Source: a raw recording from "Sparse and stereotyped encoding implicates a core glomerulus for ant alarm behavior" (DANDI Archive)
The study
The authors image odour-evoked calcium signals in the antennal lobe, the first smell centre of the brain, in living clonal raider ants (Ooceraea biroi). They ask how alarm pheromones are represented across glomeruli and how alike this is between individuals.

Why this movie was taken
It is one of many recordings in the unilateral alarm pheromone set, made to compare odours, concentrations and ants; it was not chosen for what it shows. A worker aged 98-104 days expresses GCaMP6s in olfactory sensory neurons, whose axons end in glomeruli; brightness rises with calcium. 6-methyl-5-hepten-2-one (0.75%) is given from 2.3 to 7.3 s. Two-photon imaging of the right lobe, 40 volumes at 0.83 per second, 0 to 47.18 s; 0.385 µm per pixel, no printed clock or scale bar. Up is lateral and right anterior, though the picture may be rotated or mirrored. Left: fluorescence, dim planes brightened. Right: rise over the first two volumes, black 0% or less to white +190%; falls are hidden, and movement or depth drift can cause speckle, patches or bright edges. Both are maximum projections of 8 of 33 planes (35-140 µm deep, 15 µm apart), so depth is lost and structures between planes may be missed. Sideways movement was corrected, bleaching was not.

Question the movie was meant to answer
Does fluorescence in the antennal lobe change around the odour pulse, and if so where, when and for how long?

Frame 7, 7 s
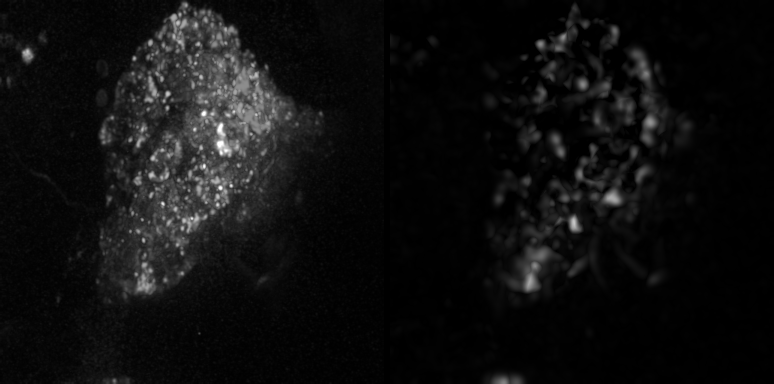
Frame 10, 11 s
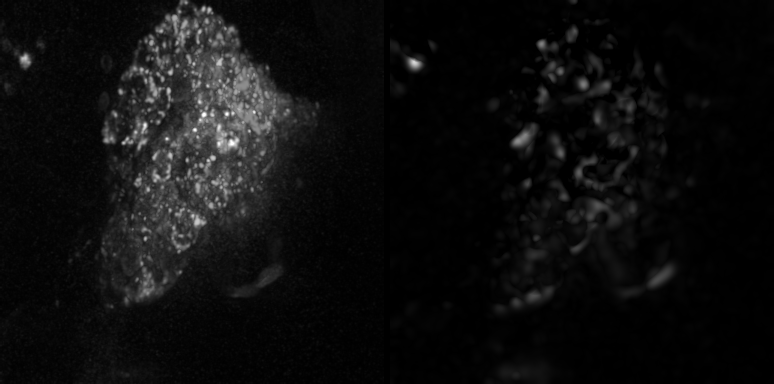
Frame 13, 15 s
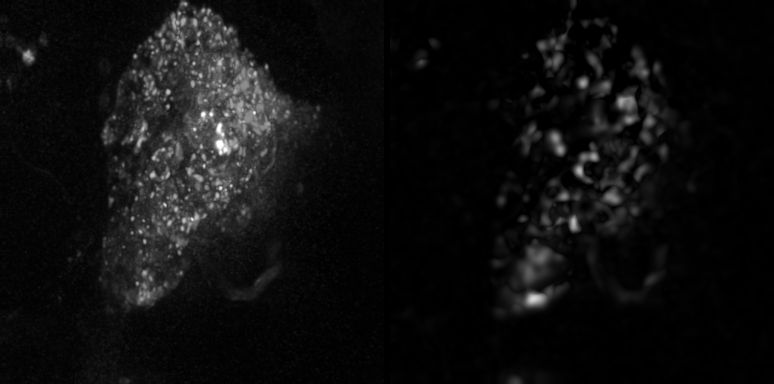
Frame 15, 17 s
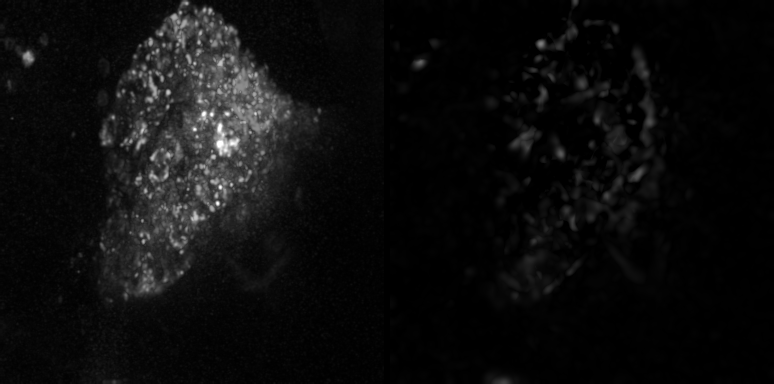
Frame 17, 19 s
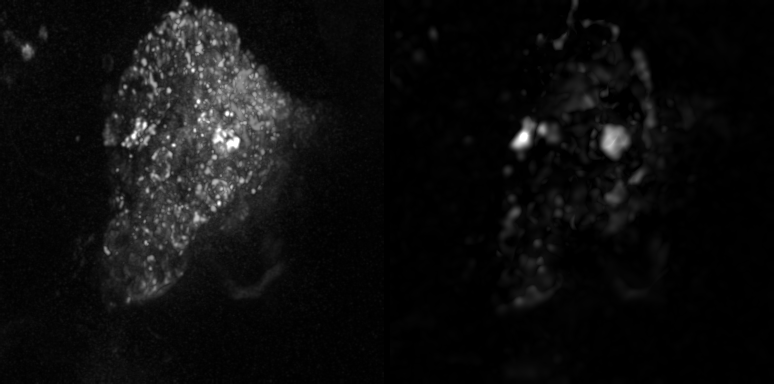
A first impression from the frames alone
Weak early input is followed by a near-simultaneous strong step at separate glomeruli about 12 s after odour offset. Seen: the posterior terminals rise weakly at about 10-11 s and stay slightly raised to 17-18 s. A faint rounded rise lies in the outline of the anterior-central glomerulus at 10, 12 and 17-18 s. All three sites then become strong within one volume between 18 and 19 s, while most of the lobe stays dark. Known: in insects generally, each glomerulus is usually fed by neurons sharing a receptor, and a first arrival of odour should drive input within about a second. Inference: a common step in separate axon populations after a weak precursor suggests a shared cause. Candidates are a second or late odour arrival, release of a shared presynaptic brake (for example GABA from local interneurons), self-exposure to odour the ant itself releases, or a depth shift that unmasks an already strong response. My summary says a second trial in this ant rose sooner, so the latency is variable.

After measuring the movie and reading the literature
Sudden late brightening probably reflects brain tissue shifting
Three spots in one ant's smell centre seem to light up together about 12 seconds after an odour ends, but the surrounding tissue changes its appearance over the same two to three scans, so much of the jump is probably tissue moving through the imaged planes and exposing a response that, in at least one spot, had begun about 10 seconds earlier.

In these ants the axons of smell neurons glow more when active. An alarm pheromone was given from 2.3 to 7.3 s. The first reader saw three glomerular sites stay weak until 18 s, then jump together, and listed neural causes and a depth shift as candidates. The tests that would settle it, single-plane traces and a blank-air trial, could not be run.

The jump is real in the pixels at 3 of 3 sites: between frames 16 and 17 the posterior site goes from 17 to 119% above baseline, its small neighbour from 5 to 48%, the anterior-central site from 21 to 106%. The weak precursor from 9.7 s is present at 2 of 3; the small neighbour lacks it.

The best-supported candidate is the tissue shift. The speckle of the lobe works as a fingerprint of the tissue in view. Far from the sites it turns over between frames 16 and 18. Frame 1, before odour, already has the late fingerprint, so odour-driven activity did not make it. In the same ant's second trial the tissue flips repeatedly, and at 8 of 11 flips all three sites jump in the same direction, down as well as up; 3 of 11 do not fit. Correlations are 0.63-0.79 against at most 0.28 by chance shift. Linked changes of tissue and brightness also occur in three more of the five other movies, and not in the steadiest one.

A response remains. Frame 1 shares the late fingerprint but is 4-6 SD dimmer than predicted at 3 of 3 sites. At similar fingerprints the posterior site is 41 at frame 4, 75 and 61 at frames 10-11, and 71-72 at frames 21 and 31. So at that site the response had begun by about 9.7 s and was already near some later values.

Several results count against a full explanation by movement. Frame 17 is brighter than its fingerprint predicts at 2 of 3 sites (3.0 and 2.4 SD). The largest fingerprint change comes one volume after the jump, and the change at the jump ranks only 9th of 32. In this movie only 3 of 6 large switches move all sites as expected, and the anterior-central site fails the correlation test (0.32; null 0.47). That site also sits 1.5-4.3 SD below prediction in frames 9-16, so it may have kept rising. A smaller true step is therefore not excluded.

That the shift is in depth is inferred; its cause is untested. The projection and the two-volume baseline could produce such a step. The source paper could not be read; axial motion mimicking activity is known (PMC7318612), and a follow-up from the group drops trials for motion (PMC11265976). Nothing new in biology is claimed.

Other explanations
(a) True common neural step (late odour, self-released odour, presynaptic disinhibition) as the main cause: about 20%. For: frame 17 overshoots in 2 of 3 sites, the largest texture change lags by one volume, the jump is confined to sites that later stay bright. Against: texture turns over in the same 2-3 volumes; reversible lockstep steps in the repeat. No rival mechanism was tested. A mixture of (a) and the tissue shift is quite possible. (b) Movement alone, no response: about 3%; against, frame 1 shares the late texture but is dim at 3 of 3 sites. (c) Activity changes the texture: about 2%; against, frame 1, and the same switch in remote lobe. (d) The odour makes the ant move, which shifts the tissue: untested, compatible with the main explanation. (e) Bleaching or repeated frames cannot make a rise and no frame repeats.

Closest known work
Nearest opened: PMC7318612 (opened: passages around search words, mainly abstract and key points): axial shifts of several microns change apparent fluorescence and distort activity correlations in awake mice. Same kind of artefact; differs in animal and single-plane imaging. PMC11265976 (opened, Methods and captions): same species, indicator and rig, with trials dropped for motion artefacts in projections; no late step described. What is left as new is only the diagnosis of this recording, not biology. Abstract only, not opened: PMC5960692 (post-stimulus calcium responses in Drosophila receptor axons), PMC13066794 (OFF responses in locust and mouse second-order stages), PMC11449909 (offset coding in moth receptor neurons).

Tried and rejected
Repeated frames: none. Sideways drift: at most 0.3 px. Linear regression on whole-lobe texture left a step of 31 grey levels at the posterior site with three components, which counts against a full explanation by texture. My first statement that the other four movies show no comparable step was too strong: with one criterion, rec_16001637 has 6 and rec_15994014 has 4 steps of at least 30% at their brightest sites, mostly with texture change. My first list of switches in the repeat picked the favourable ones; the full count is 8 of 11. In all a check counts the sign of the texture axis was chosen to agree with the sites overall, so agreement counts are somewhat inflated. One common step in the repeat (28->29) had no texture change (rank 32 of 32). rec_16001010 is the steady contrast: 1 switch, 0 of 2 sites followed, no common steps. Projection: yes, it could produce the step. The maximum over 8 planes 15 um apart hides depth, and the baseline of two volumes that differ in texture (correlation 0.57) can make a shifted bright glomerulus look like a large rise.

